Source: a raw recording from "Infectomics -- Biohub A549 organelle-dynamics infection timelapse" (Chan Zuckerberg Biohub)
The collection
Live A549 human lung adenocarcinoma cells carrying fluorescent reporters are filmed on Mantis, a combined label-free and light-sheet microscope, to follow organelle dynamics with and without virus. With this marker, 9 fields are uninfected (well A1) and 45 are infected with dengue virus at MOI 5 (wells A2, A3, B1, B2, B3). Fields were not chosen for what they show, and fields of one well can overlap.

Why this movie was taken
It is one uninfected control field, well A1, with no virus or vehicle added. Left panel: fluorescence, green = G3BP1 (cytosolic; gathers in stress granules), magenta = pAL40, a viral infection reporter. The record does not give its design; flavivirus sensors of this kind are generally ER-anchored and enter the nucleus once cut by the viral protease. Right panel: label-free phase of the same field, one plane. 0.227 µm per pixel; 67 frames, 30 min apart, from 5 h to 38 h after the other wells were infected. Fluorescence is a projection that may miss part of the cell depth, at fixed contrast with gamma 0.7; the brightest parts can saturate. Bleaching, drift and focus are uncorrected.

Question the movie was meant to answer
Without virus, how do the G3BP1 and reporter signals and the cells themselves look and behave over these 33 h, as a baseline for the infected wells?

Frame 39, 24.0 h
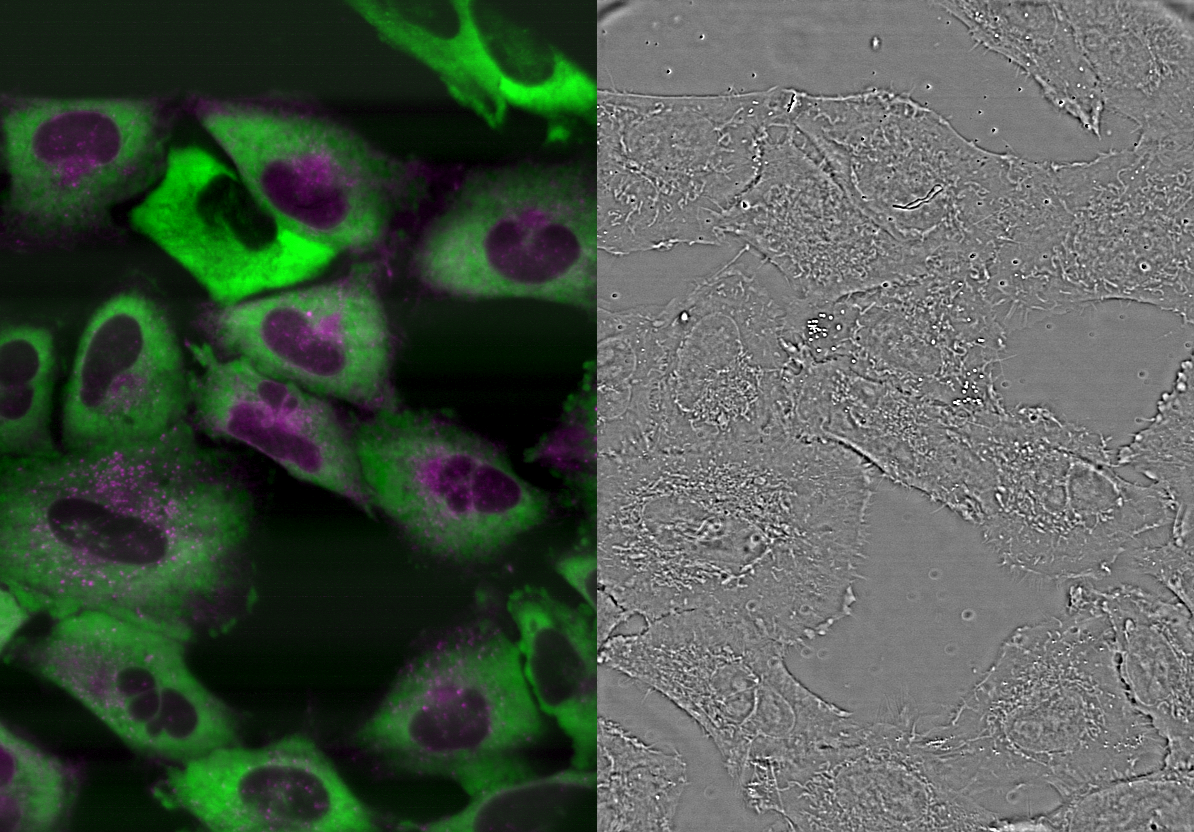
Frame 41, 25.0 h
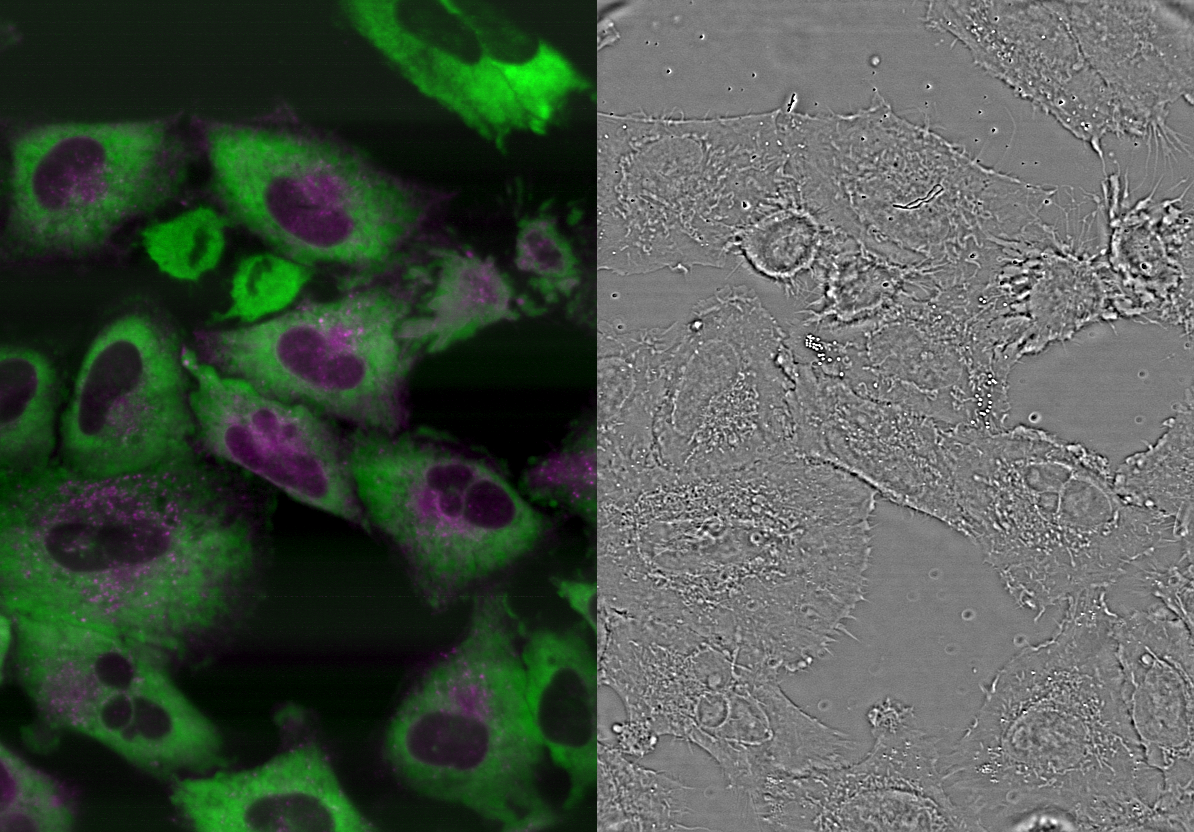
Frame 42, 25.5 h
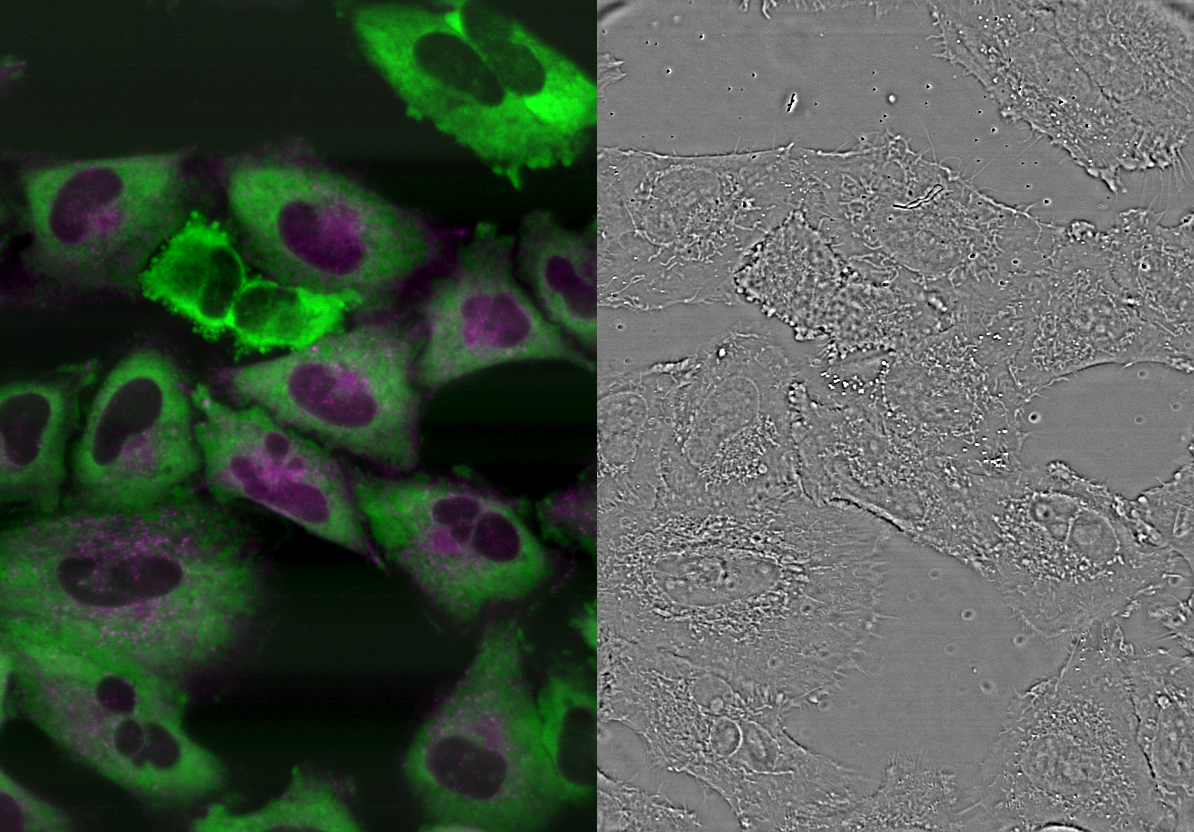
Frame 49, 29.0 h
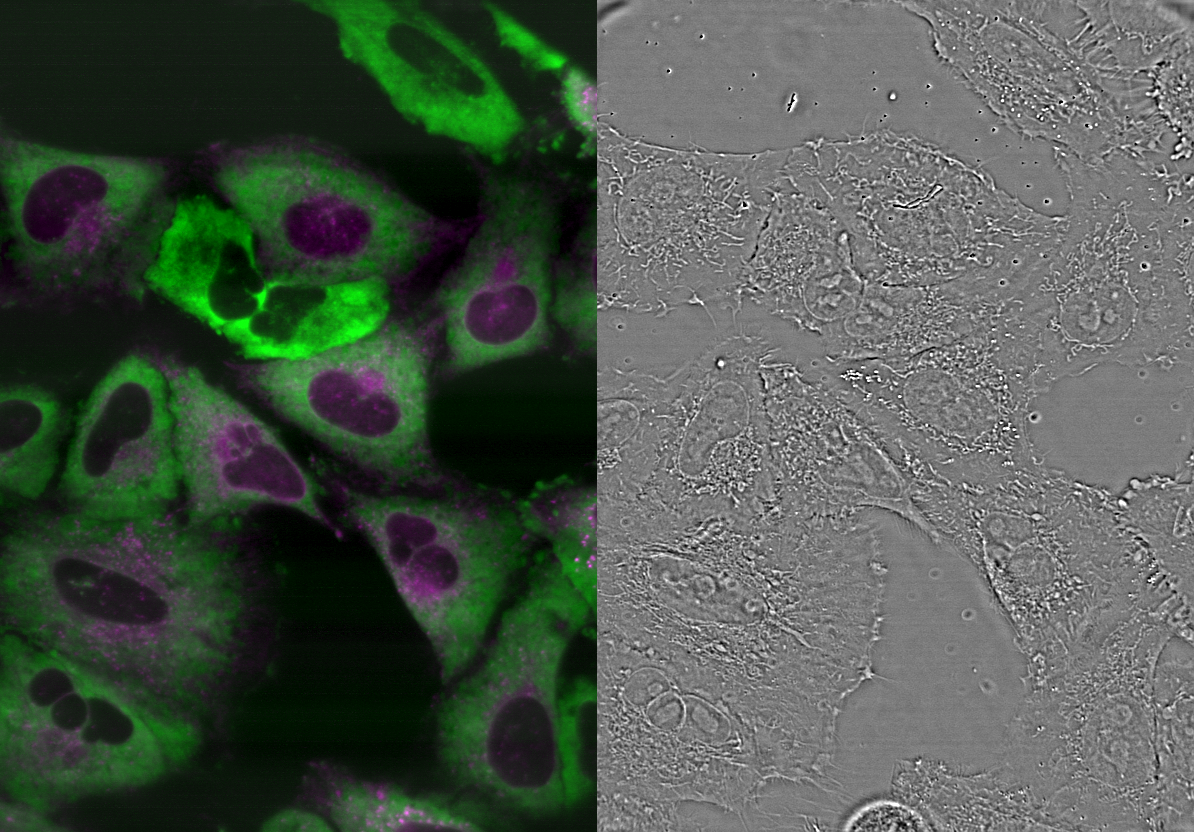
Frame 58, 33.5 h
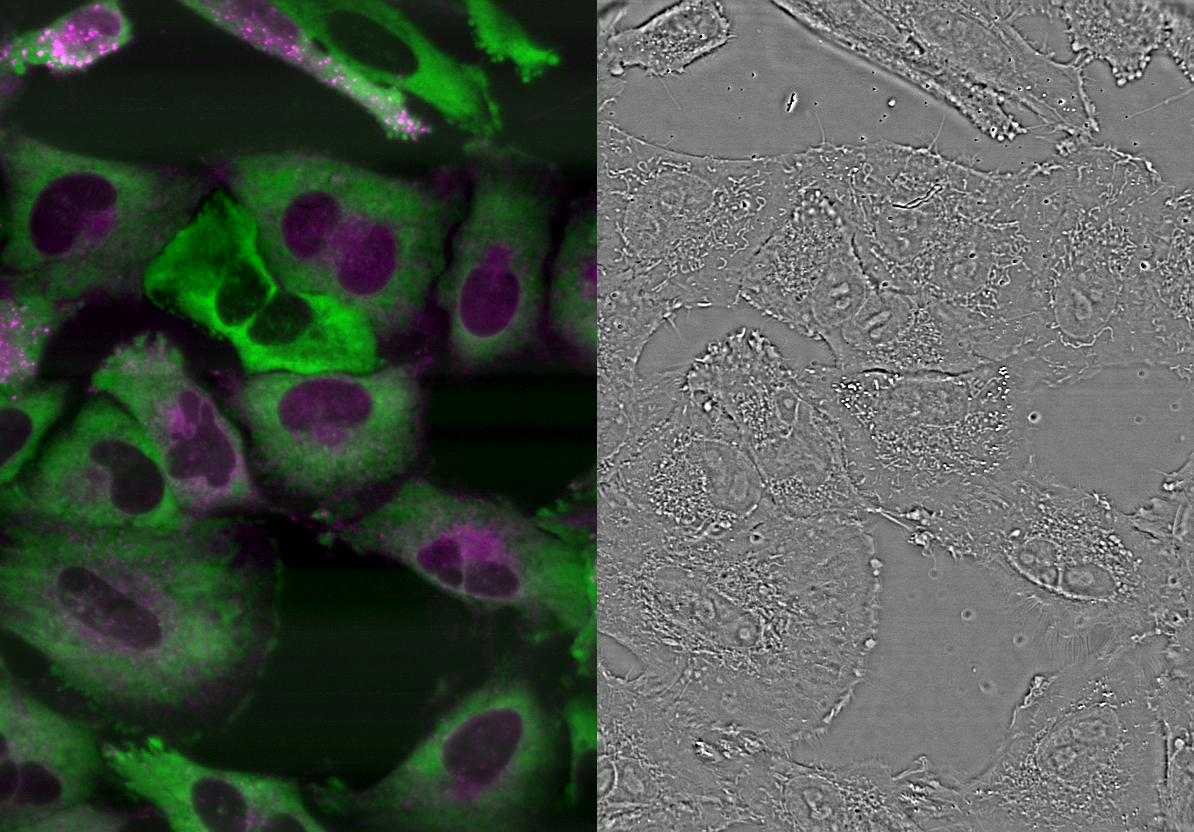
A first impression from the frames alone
PAL40 gathers over the nucleus and the perinuclear cluster disappears in the hours before mitosis. Seen: the pAL40 cluster lies beside this nucleus at 24 h and drifts over it by about 25.5-27.5 h. By 28.5-30 h there is no separate cluster, and pAL40 appears as speckles across a rounder nucleus. The cell enters mitosis by 31.0 h. The round-nucleus cell right of the gap also had pAL40 dots over a smaller nucleus at 13.0 h, half an hour before rounding. The notes stress a post-mitotic mimic of activation; this would be a pre-mitotic one, lasting longer and harder to recognise because the cell is still flat. Inference: the Golgi/centrosome region moves over the nucleus in G2, or some reporter enters the nucleus in late G2.

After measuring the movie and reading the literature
Reporter cluster shifts over nucleus before division
In five of twelve uninfected cells followed before division, the reporter cluster lay over the nucleus two to three hours before rounding and then cleared or scattered; nothing suggests it entered the nucleus, and this resembles, without fully matching, what the Golgi is known to do.

The finding says that before mitosis the pAL40 cluster gathers over the nucleus, then vanishes as a cluster, and may mimic viral activation. After longer tracking it is partly right.

What fails first. In the named cell the timed drift is not there: the cluster already overlaps the nucleus at 24 h, without trend to 28 h. Markers and z-stacks needed to tell over from inside are absent, so that question cannot be closed. Across cells, the within-cell rise in overlap is not significant (5 of 8 dividers, 14 of 31 comparison tracks).

What holds. In the named cell the compact cluster breaks up in the last 1.5 h into puncta over the nuclear face and then round its rim. A neighbour the first reader missed does the same before rounding at 24.5 h, and a cell in another field does so in its last flat frames. Among dividers with a compact cluster this is 3 of 7, against 1 of 16 comparison tracks (p=0.067); a smaller rise in spread occurs in 11 of 12 against 21 of 34 (p=0.005).

At 3 to 2 h before rounding, the cluster lies over the nucleus in 5 of 12 dividers against 3 of 34 comparison tracks (strict mask 4 of 12 against 1 of 34; p about 0.01-0.02, uncorrected, thresholds set after the fact). Two of four other fields contribute. Yet 12 of 34 comparison cells also have such an episode at some time, so it is not specific to division. All fields are one well.

The apparent nuclear ratio rises in 7 of 8 cells before falling in 11 of 12. Real entry is not excluded, but in two cells G3BP1 haze appears over the nucleus together with the cluster (by eye), as overlying cytoplasm would give. The projection itself can therefore produce a 'nuclear' signal, and mask leakage exaggerates it. Uninfected dividers peak at 1.91; in the one infected field measured at frames 30-39 the median ratio was 13.6 (28 nuclei, 93% above 1.6; red can saturate). A strong intensity threshold separates them, though weak early activation was not tested.

Golgi identity and cause are inferred. The nearest paper opened, Frye et al. (PMC7290758), shows the Golgi encircling the nucleus in G2 and prophase fragments above and beneath it in RPE1. BICD2/dynein tethering of centrosomes in G2 (PMC2850381) is a possible mechanism. A compact cluster over the nucleus hours earlier is somewhat different, and is all that is left as new. The practical lesson is modest: near divisions, judge activation by nuclear intensity, not by dots or a cluster seen over the nucleus.

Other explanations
1. Some reporter enters the nucleus in late G2. For: nuclear ratio rises in 7 of 8 dividers at -5 to -2 h relative to earlier (p=0.10), even the lower-quartile nuclear signal in 6 of 8 (p=0.09). Against: it falls again in 11 of 12 before rounding; the rise coincides with overlying cluster, and G3BP1 haze appears with it in C and o2b. About 7%.
2. Cluster-over-nucleus is ordinary interphase wandering, unrelated to division. For: 25 of 48 short comparison tracks had one frame >=0.5; 12 of 34 long tracks had a 1.5 h window >=0.5 (21 of 178 windows); within-cell rise not significant. Against: 5 of 12 v 3 of 34 at matched time. About 20%.
3. Lysosomes/late endosomes form part of the cluster (coarse puncta in C, o2b). Not excluded; about 30% for some puncta, compatible with the main reading.
4. Cell thickening or rounding near mitosis alters the projection. May explain part of the last-frame changes; A and B are still flat when scattering begins.
5. Mask leakage into the G3BP1-poor cluster notch inflates overlap. Present; the stricter mask keeps 4 of 12 v 1 of 34.

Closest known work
Nearest, opened in passages: PMC7290758 (Frye 2020). Live 3D Golgi/centrosome imaging in RPE1: Golgi spreads round the nuclear equator during S/G2; in prophase fragments lie above/beneath the nucleus and gather at centrosomes (7 of 8 cells before envelope breakdown). Same: perinuclear ring, dots over the nuclear face, pre-division rearrangement. Differs: it finds compact Golgi rare in S/G2, whereas here a compact cluster sits over the nucleus 2-5 h before rounding and scatters only later; cell line and marker differ. Captions (Fig. 2, Fig. S2e-h) suggest they show the prophase part.
PMC2850381 (opened in passages): BICD2/dynein tethers centrosomes to the nuclear envelope in G2; a possible cause, untested here.
PMC8834581 (opened in passages): review of Golgi unlinking in G2.
PMC9640912 (opened in passages): FlavER, an ER-anchored dengue protease reporter; nuclear translocation not seen in mock U2OS (n=12); division not discussed in the passages read.
PMC4895030 and PMC10941482 (abstracts only): Golgi checkpoint.
Left as new: only the A549/viral-reporter case and the compact cluster over the nucleus hours before division.

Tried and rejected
My first version called migration over the nucleus excluded and the nuclear ratio simply falling. That used a -5 to -2 h baseline, which hides an earlier rise; longer tracks reversed the first point, and it is withdrawn. Its statement that ratios stay below 1.5 was also wrong: the maxima per dividing cell reach 1.61 (A), 1.72 (o2b), 1.91 (o4a).
Measurements against or null: topover net change to the last 1.5 h, 3 of 8 up, p=0.72; strict overlap net, p=0.88; spot density, solidity, area, contrast no different; first spread test p=0.012, one of eight metrics, uncorrected; first nuclear-ratio test p=0.07.
Limits: comparison tracks are automatic, anchored on clean dark nuclei (which favours low overlap), and unlisted divisions were not excluded. Dropped: o2a, o2d (poor masks). o5b late masks are poor. The lobed main-movie cell (rounded frame 8) was judged by eye: its cluster stays compact to the last flat frame. Phase correlation found no field overlap (peak <=0.13), a weak test.

